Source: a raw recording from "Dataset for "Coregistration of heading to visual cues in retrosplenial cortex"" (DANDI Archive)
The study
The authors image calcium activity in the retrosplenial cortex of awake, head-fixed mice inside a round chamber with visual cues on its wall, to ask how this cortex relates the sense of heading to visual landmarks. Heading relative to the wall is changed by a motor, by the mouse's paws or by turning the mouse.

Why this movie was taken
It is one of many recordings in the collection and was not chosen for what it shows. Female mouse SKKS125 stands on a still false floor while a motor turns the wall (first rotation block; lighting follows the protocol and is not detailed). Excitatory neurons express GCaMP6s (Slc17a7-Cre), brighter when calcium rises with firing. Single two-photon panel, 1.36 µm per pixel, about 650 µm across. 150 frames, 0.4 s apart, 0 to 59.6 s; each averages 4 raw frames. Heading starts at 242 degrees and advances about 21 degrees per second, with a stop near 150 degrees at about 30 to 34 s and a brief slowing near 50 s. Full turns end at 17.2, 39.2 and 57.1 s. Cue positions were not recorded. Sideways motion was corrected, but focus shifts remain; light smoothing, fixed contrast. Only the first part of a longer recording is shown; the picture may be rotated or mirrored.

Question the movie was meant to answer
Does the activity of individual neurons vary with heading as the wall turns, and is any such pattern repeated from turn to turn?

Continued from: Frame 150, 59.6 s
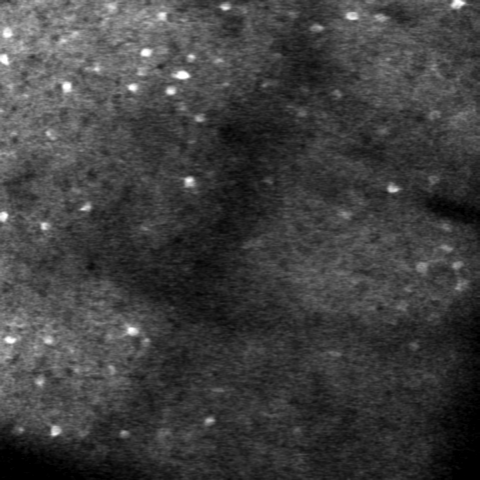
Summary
Excitatory retrosplenial neurons bring calcium in as they fire, and GCaMP6s reports this with a quick rise and a decay lasting a second or more. With the mouse still and the wall turning, visual motion and cues reach this cortex without matching vestibular rotation signals. In other work, visual motion alone changed the firing of 52 of 120 retrosplenial angular-velocity cells, more weakly than real rotation did [PMC8823706].

From 0 to 59.6 s, activity passed slowly between changing sets of cells. Many stayed lit for several seconds to tens of seconds, and of 155 clearly active somata about two fifths reached half their peak in only one of the three turns. Turnover continued while the wall stood still from 30 to 34 s. On top of this, about 20 cells brightened together at 34.0 s, near the restart, and again at 54.4 s, during steady turning; smaller joint rises came at 6.0, 17.2 and 41.2 s. The 34.0 s burst decayed over about a second.

The tissue probably moved in depth near 12.4, 24.4 to 25.2 and 44.4 to 45.6 s, and more slowly during the stop. One soma was bright until about 30 s, faint from 31 to 43.6 s and bright again from 44 s, so firing and depth cannot be separated there.

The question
Individual neurons clearly change as heading changes, but the movie gives no good evidence that the patterns repeat from turn to turn. In 270 active cells, the activity-by-heading profiles of different turns were almost uncorrelated (mean 0.02, within the chance range). Simulated tuning added to a tenth of the cells was just detectable, and added to three tenths was obvious. One recording from another mouse, with wall and floor turning, gave a weak positive result by the same measure. Population similarity fell smoothly with time and did not rise after one or two full turns.

Single candidates remain. A soma beside the persistently bright cells rose near headings 290, 300 and 345 in the three turns (2.0, 20.0 and 44.0 s), but it also rose at 34.0 s near 153 degrees and was bright at most headings. An edge soma near 85 to 130 (28.4 and 49.6 s), a vessel-shadow soma near 200 to 240 (37 to 39 and 56 s) and two cells near 136 to 161 (29 to 32 and 53 s) matched in two turns but were dark at those headings in the first. With so many cells, such matches are expected by chance. The adjacent pair gives no support: its handover near heading 350 ran in opposite directions in the second and third turns. A small tuned minority cannot be excluded from three turns.

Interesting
1. Two touching neurons often swap dominance: one leads at 27.6, 34.0 and 59.6 s, its partner at 15.2, 20.4 and 46.4 s, yet both glow together near 24 and 44 s. Different inputs, local inhibition or slightly different depths could explain it. I am fairly sure of the swaps, not the cause. Volumetric imaging, then stimulating one cell while recording the other, would test this.

2. The active set drifts slowly: population similarity falls from 0.93 at 0.8 s apart to 0.41 at 17 s and 0.20 at 39 s. Slow brain-state changes, long-lasting firing and gradual depth drift are all possible, and the dark-spot pattern shows that some drift is real. Confidence in the slow change is high and in its cause low. A calcium-independent marker with pupil and movement records would help.

3. The joint brightenings at 34.0 and 54.4 s are probably shared arousal or input rather than tuning. Only the first falls near a wall restart, so a motion-onset response is not required. Confidence is moderate. Pupil and face video, and restarts at varied headings with motor sound in darkness, would separate these.

